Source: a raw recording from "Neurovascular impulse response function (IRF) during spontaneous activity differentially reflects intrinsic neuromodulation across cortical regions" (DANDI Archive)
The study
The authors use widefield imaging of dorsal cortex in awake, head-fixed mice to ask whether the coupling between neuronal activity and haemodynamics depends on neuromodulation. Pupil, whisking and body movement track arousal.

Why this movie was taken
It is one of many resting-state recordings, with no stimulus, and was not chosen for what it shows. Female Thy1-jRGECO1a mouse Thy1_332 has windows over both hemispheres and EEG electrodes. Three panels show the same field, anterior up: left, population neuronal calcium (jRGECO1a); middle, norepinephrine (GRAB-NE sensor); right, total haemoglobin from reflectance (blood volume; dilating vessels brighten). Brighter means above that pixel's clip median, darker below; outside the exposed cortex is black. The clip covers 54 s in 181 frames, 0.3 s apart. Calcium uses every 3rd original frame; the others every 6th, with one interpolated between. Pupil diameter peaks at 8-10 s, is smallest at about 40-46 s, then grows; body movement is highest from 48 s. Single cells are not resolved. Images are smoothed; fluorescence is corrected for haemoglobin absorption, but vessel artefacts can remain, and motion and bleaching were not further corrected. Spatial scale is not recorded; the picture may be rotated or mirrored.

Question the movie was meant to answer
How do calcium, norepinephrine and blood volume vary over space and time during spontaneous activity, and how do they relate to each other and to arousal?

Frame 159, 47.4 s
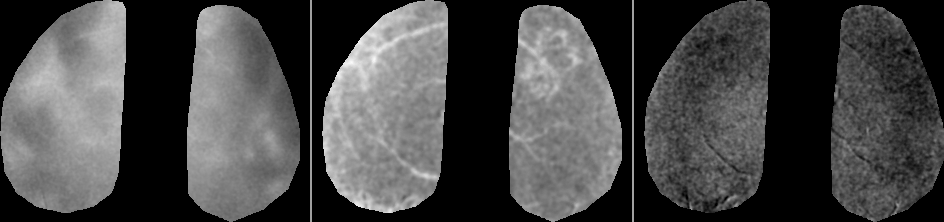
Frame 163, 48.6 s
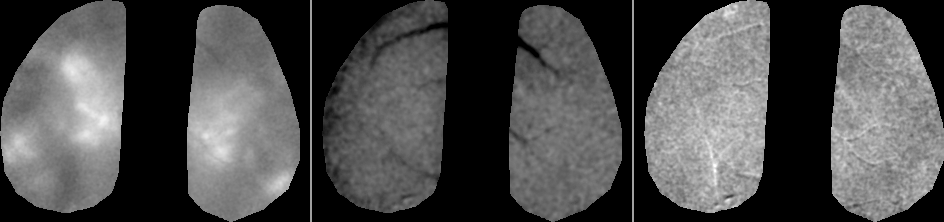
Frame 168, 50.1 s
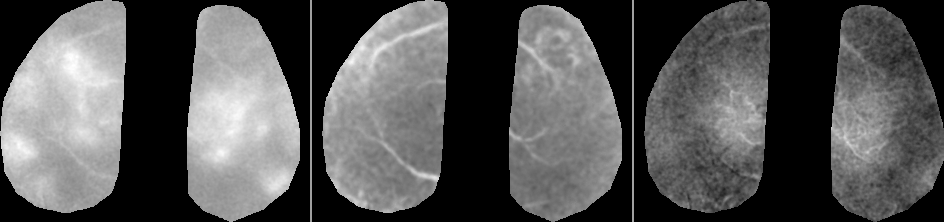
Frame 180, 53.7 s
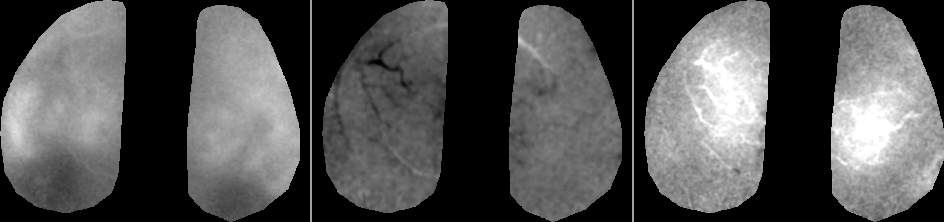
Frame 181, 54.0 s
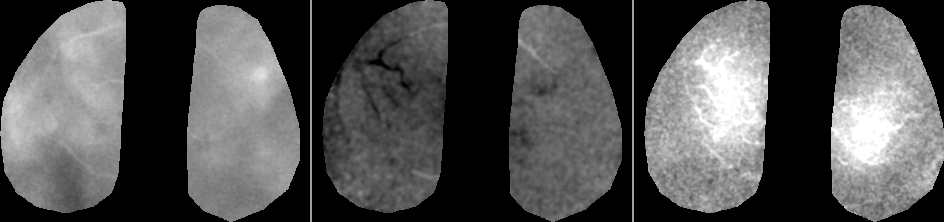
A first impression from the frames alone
Blood volume collapses over medial cortex while its neurons fire most strongly, then overshoots. Seen: medial calcium is high at 49.2-50.7 s and near the clip maximum at 52.2 s. The medial blood islands of 49.2-50.7 s are gone by 52.2 s, when blood is low almost everywhere and GRAB-NE is near its highest. By 53.7 s blood is very high over the same cortex and GRAB-NE has fallen. Ordinary vascular lag explains why the 52.2 s surge has not yet acted, but not why the earlier islands vanish despite about 3 s of continuing activity. Established: norepinephrine can constrict cortical arterioles. Inference: constriction may override local hyperaemia, and its release adds to the later overshoot. A global systemic swing added to a fixed local response, or a transient-weighted response kernel, could give the same picture.

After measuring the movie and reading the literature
Shared blood swing over mostly preserved local response
In one bout of movement, blood volume over the active midline cortex fell for about three seconds and then surged; most of the fall was shared by the whole exposed cortex, and there was no sign that norepinephrine switched the local response off, although a brief local shortfall remains unexplained.

Untested or failed first: the cause of the blood swing is not tested here, and the first reader's refutation was not met, because a local shortfall remains after the shared signal is removed.

During one late movement bout the medial cortex of both hemispheres becomes strongly active, and its blood volume rises, falls and surges. That is in the pixels. Medial haemoglobin goes from +1.3/+1.6 uM at 49.2 s to -0.8/-0.9 at 52.2 s and at least +1.8/+1.9 at 54.0 s, while medial calcium stays 4-9% above baseline.

Was local coupling overridden? Mostly not, on three measurements. About 79% (left) and 68% (right) of the fall is shared by the remaining cortex. The medial excess of calcium drops from about 4% to 1% between 48.9 and 50.4 s as other areas join, so a response lagging about 1.2 s should fade and return. A shared trace from the opposite hemisphere plus that lagged contrast predicts medial blood with cross-validated R2 0.84 and 0.77. Forecasting from data before 48 s works on the left but is too small on the right.

The exception is 52.2 s, when local gain is 0.56 and islands are about 0.3-0.5 uM too small in most region choices. With the opposite-hemisphere trace this survives on the left (-0.47) but not the right (+0.08). Such dips are not rare: 7 of 57 eligible frames here.

Does norepinephrine explain it? Gain was normal at 50.4 s with GRAB nearly as high. It was also normal at 52.8 s, but that frame has the strongest vessel relief and I give it little weight. No GRAB-linked loss of gain appeared in 0 of 5 calcium movies; injected effects show the test was adequate in 3 of them. High-GRAB frames had low gain in 14 of 50, against 73 of 285 overall. Against this reading, a GRAB-by-calcium term improves the in-sample late fit, though not the cross-validated one, and 5 of 11 high-GRAB troughs have low gain. One exceptional event is not excluded.

Norepinephrine may still drive the shared swing, as the dataset abstract proposes. GRAB and blood are anticorrelated in the same frame, and the mutant sensor also anticorrelates with a much smaller slope, so absorption residue probably contributes (inference). Aliasing by 0.6 s sampling could add to the swing and cannot be tested here.

Additive local and pupil-linked global haemodynamics are published (PMC4922613). Little is new: a weak test against gating in five short clips.

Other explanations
(1) Norepinephrine overrides local hyperaemia: about 10%. For: gain 0.56 at 52.2 s with GRAB +3.28%; the in-sample late fit improves with a GRAB-by-calcium term; one of 3 high-GRAB troughs in this movie, and 5 of 11 over 5 movies, have low gain; in the one-hemisphere mouse median gain is 0.66 at high and 0.94 at low GRAB. Against: gain 1.05 at 50.4 s with GRAB +2.95%; interaction -0.03 (p 0.32) here and null at lags 0-3.6 s; others +0.32, +0.07, +0.05, -0.02. Positive control: an injected 50% loss in the top 20% of GRAB frames is detected in 92%, 92% and 82% of simulations in the main movie, 16137886 and 16137780, but only 28% and 15% in 16137865 and 16137848. In 16137865 the interaction term does raise cross-validated R2 (0.13 to 0.26), but its sign is more gain with GRAB. A single exceptional event is not excluded. (2) Norepinephrine contributes to the shared fall: about 40%, compatible with the main account. For: dataset abstract; r -0.70. Against: zero-lag peak, and stronger with blood leading by 0.6 s (-0.45) than GRAB leading (-0.28); sensor kinetics and 0.6 s sampling weaken this. In 16137780 lags with GRAB leading are nearly as strong as lag zero (-0.31, -0.27), which favours it. (3) Residual haemoglobin in GRAB inflates the link: about 60% that it contributes. For: mutant sensor r -0.36; local mirror r -0.41. Against: mutant slope -0.21 versus -1.73% per uM; local spatial correlation in the mutant is +0.44. (4) Onset-weighted kernel: about 10%; adding an onset term did not improve any of 5 movies and left gain at 52.2 s at 0.57. (5) Movement: unlikely for 52.2 s, possible at 52.8 s; displacement itself not measured.

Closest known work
Nearest opened paper: PMC4922613 (passages): haemodynamics in awake mouse visual cortex are a sum of a local and a pupil-correlated global component, with the noradrenergic system suggested as contributor; same additive structure, but stimulus-driven, without calcium or NE imaging. It names multiplicative pupil interactions as something models could investigate. Left as new here: only a weak check, in 5 one-minute clips from 4 recorded sessions or more, that GRAB does not scale local gain. Dataset record 001543 (opened): same recordings, says NE must be added to calcium; does not describe this bout. PMC10923894 (passages): loss of noradrenergic neurons both enhances and attenuates stimulus hyperaemia. PMC11931294 (passages): locomotion first lowers haemoglobin in draining and meningeal veins, then raises it; different compartment and timing. PMC12119086 (passages): activity-independent GFP changes at locomotion explain much of GRAB responses in two-photon imaging. PMC11177117 (passages): similar imaging system. PMC9010417 and PMC7556878: search abstracts only.

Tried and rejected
Medial calcium alone as predictor of absolute blood (cross-validated R2 below zero); calcium alone over all tiles gives -0.11, 0.10, -0.07, -0.10, 0.34 in five movies. GRAB gating of local gain with circular-shift nulls and lags and injected positive controls. Onset kernel. Earlier sustained calcium or recent rise as gain modulators: 0.00 and 0.02 here, but -0.19 to +0.40 and -0.18 to +0.28 in the others, without significance tests. Region choice: sign of the 52.2 s shortfall persists. An additive GRAB term raised contrast CV R2 from 0.69 to 0.78 (L) and 0.44 to 0.58 (R); ambiguous, because GRAB locally mirrors blood in the same frame. Data processing: decimation to 0.6 s without known averaging could alias heartbeat or breathing into the shared swing (not testable here); interpolation cannot create the even-frame values; median subtraction shifts offsets only; clipping affects the overshoot; a clip ending at 54 s cuts the overshoot. Heart rate, respiration, blockade and true displacement could not be measured.

